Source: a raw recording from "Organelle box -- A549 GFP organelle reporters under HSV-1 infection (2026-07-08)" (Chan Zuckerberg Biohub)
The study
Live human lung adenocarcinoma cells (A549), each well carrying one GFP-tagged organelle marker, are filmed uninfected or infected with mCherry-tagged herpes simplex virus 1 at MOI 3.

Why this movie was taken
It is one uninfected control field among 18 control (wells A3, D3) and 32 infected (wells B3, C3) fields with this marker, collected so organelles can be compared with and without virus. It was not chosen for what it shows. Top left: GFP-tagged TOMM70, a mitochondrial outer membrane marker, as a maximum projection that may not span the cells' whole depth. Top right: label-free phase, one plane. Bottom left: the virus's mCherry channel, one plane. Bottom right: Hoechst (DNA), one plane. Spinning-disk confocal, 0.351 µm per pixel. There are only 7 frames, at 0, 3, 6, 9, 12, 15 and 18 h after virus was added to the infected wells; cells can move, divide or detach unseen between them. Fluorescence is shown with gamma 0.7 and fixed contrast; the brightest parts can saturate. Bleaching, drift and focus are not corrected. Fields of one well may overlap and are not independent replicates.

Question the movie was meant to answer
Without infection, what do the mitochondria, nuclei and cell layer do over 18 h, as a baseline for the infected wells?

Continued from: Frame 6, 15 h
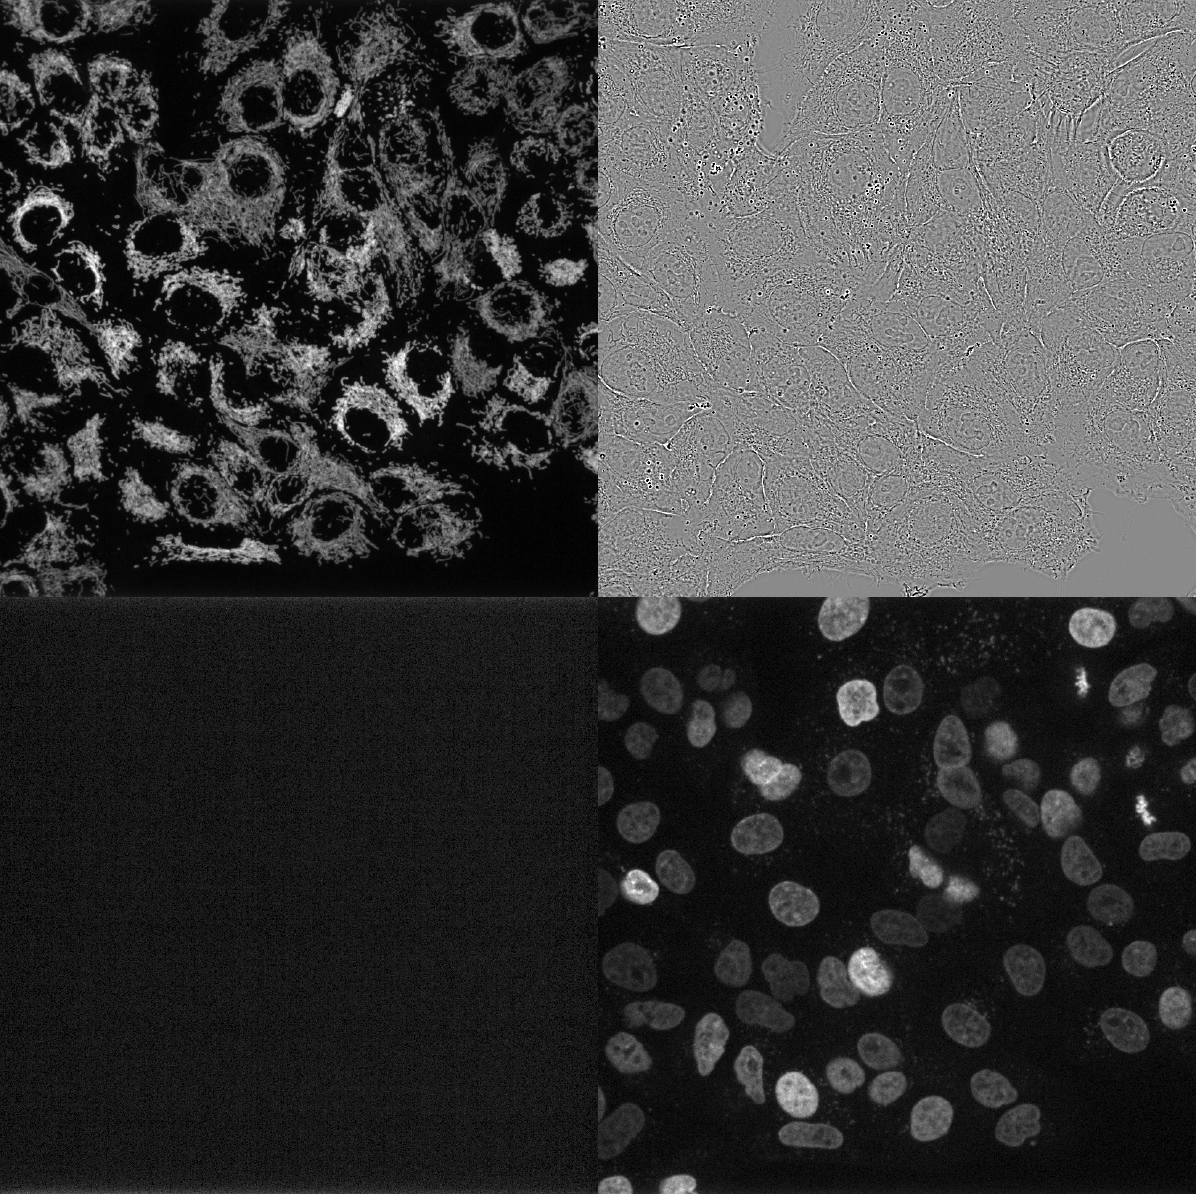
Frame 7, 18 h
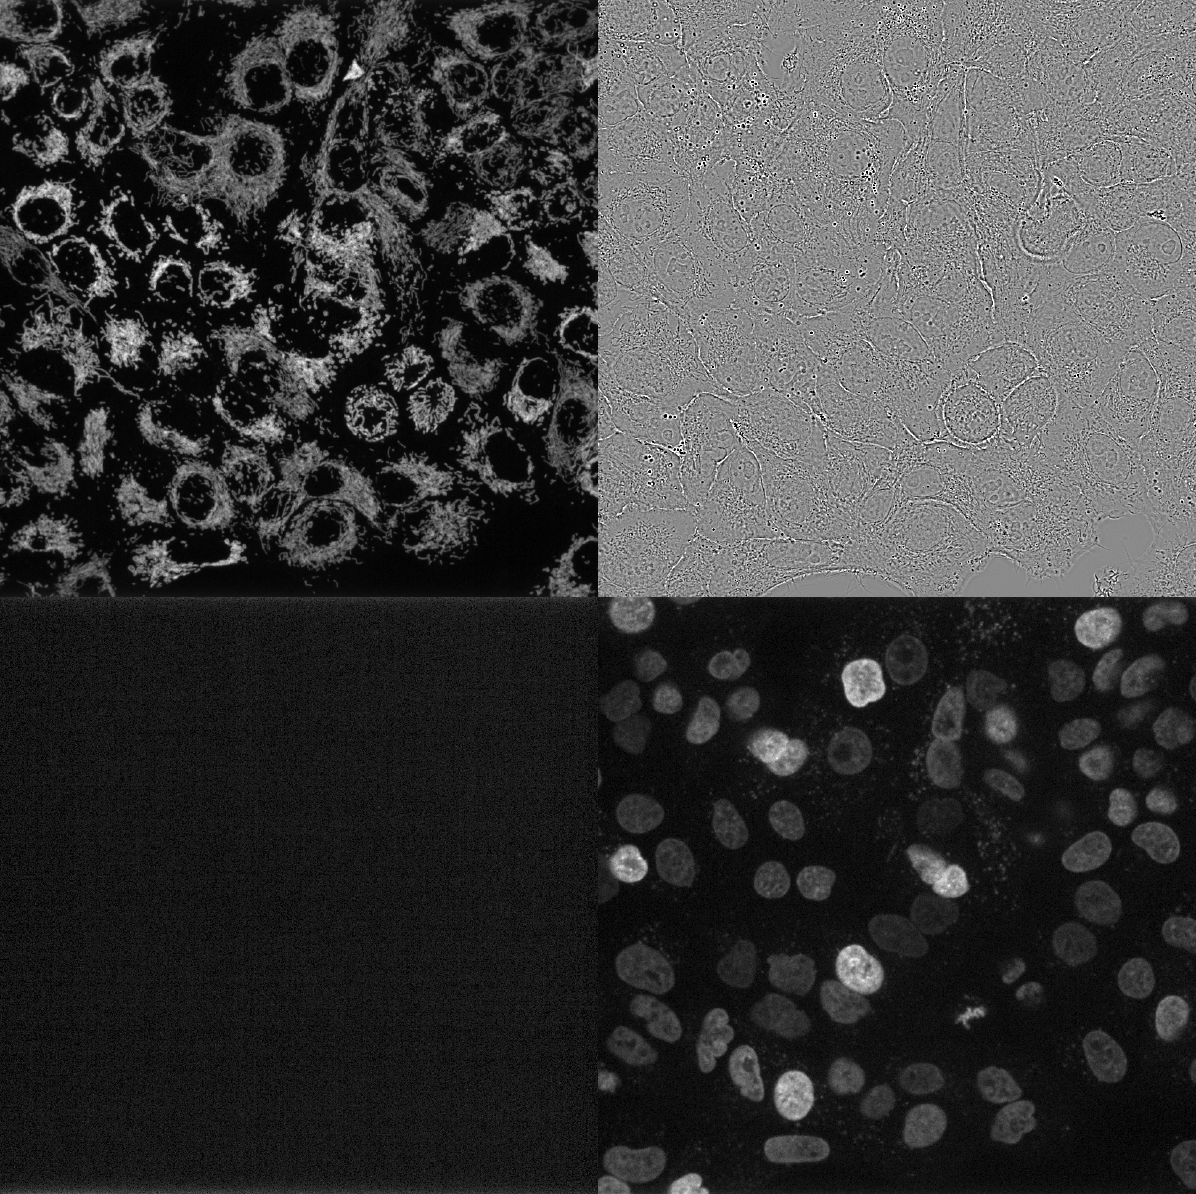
The two neighbours that carried dense mitochondrial clumps since 0 h have now entered division almost together, which argues against lasting, disabling stress. One is rounded in phase, with jagged condensed chromosomes inside a ring of short mitochondria. The other has probably just divided: two small, faint nuclei sit side by side, each with short, partly radial mitochondria. Dense clumping therefore did not prevent cycling; whether it always opens before mitosis cannot be told, since one clump was still a crescent at 15 h. Small paired nuclei at 0 h and near-synchronous mitosis suggest sisters completing roughly one cycle.

Left of centre, two large-nucleus cells have given way to four smaller nuclei, each with a partial or complete mitochondrial ring. At upper right, new nuclear pairs replace the two clear metaphases; the middle figure's fate is uncertain. Nearby, a cell with a large, bright nucleus at 15 h has been replaced by a rounded body with short mitochondrial threads and two faint Hoechst patches about 13 µm apart. Chromosomes separating above the imaged plane would give this; a dying or detaching cell is the alternative.

The central bright pair stays compact. Cells have sealed the upper gap, leaving a proliferating layer with mostly short rods and threads and bare substrate only at the lower margin.

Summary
Uninfected A549 cells kept a mitochondrial network that changed shape with migration and division while the layer grew and sealed. Countable nuclei rose from roughly 55 at 0 h to nearly 80 at 18 h, mostly through division but partly through cells entering the field. Most interphase cells held threads and rods around an intact nucleus. Mitotic cells rounded up, condensed their chromatin and usually surrounded it with a ring of short mitochondria, seen at 6, 12, 15 and 18 h, and a probable telophase was caught at 3 h; in other mammalian cells, CDK1-driven fission through Drp1 produces the short pieces (PMC7998912). Daughters inherited mitochondria, and the cell in mitosis at 12 h had two flattened, smooth-nucleus daughters by 15 h. Short, coarse mitochondria at the centre, seen clearly at 12 h around recently formed nuclei, persisted in part to 18 h. Two neighbours with dense clumps since 0 h loosened them gradually; by 18 h one was in mitosis and the other had probably divided. Cell-free area fell from about 20% of the field to about 2%.

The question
The movie answers it clearly for this field, but only partly as a general baseline. Without infection, mitochondria stay mostly as threads and short rods, with some perinuclear clumping, local coarse pieces and mitotic fragmentation; nuclei are mostly smooth and intact; and the layer divides, spreads and nears confluence. The 0 and 18 h frames show the overall change, and 3, 6, 12, 15 and 18 h show mitosis. The mCherry channel stays at background, whereas in one infected field of the set it rises from 9 h. Two other uninfected fields, one from this well and one from well A3, also filled in and held mitotic figures at 18 h. Clumped or ringed mitochondria, rounding and condensed DNA are therefore not specific to virus. Three-hour gaps leave most divisions, and any death, inferred. One field cannot give rates, and TOMM70 does not report mitochondrial function.

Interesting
1. Two neighbours shared dense mitochondrial clumps, then reached division almost together. They may be sisters that inherited the same mitochondrial state and cell-cycle timing. Their clumping and late mitosis are clear; kinship is only probable. Ten-minute imaging with a FUCCI cell-cycle reporter, starting before the mother divides, would test this.

2. Several of the brightest Hoechst nuclei, including the compact central pair and a large nucleus below it, show no later division. Yet the brightest nucleus at 0 h, the mother of that pair, did divide, so brightness alone does not block mitosis. The dye may accumulate in cells with poor efflux and slow them, since Hoechst can trigger a DNA-damage response in live cells (PMC6123973), or they may be polyploid, stressed or products of faulty segregation. Persistence is clear; the cause is a guess. Hoechst dose series, ABCG2 inhibition and γH2AX and p21 staining would separate these.

3. Faint Hoechst puncta outside nuclei are present from 0 h and become more than twice as numerous around the upper-centre cells by 15 and 18 h. They also increase in two other uninfected fields. TOMM70 signal at the puncta is no higher than a few micrometres away, which gives no support for mitochondrial nucleoids, though the DNA image is one plane and the mitochondria are a projection. Dye in lysosomes, debris or mycoplasma remain possible. The increase is fairly certain, though focus may contribute. LysoTracker, anti-TFAM staining, z-stacks and mycoplasma PCR would identify them.

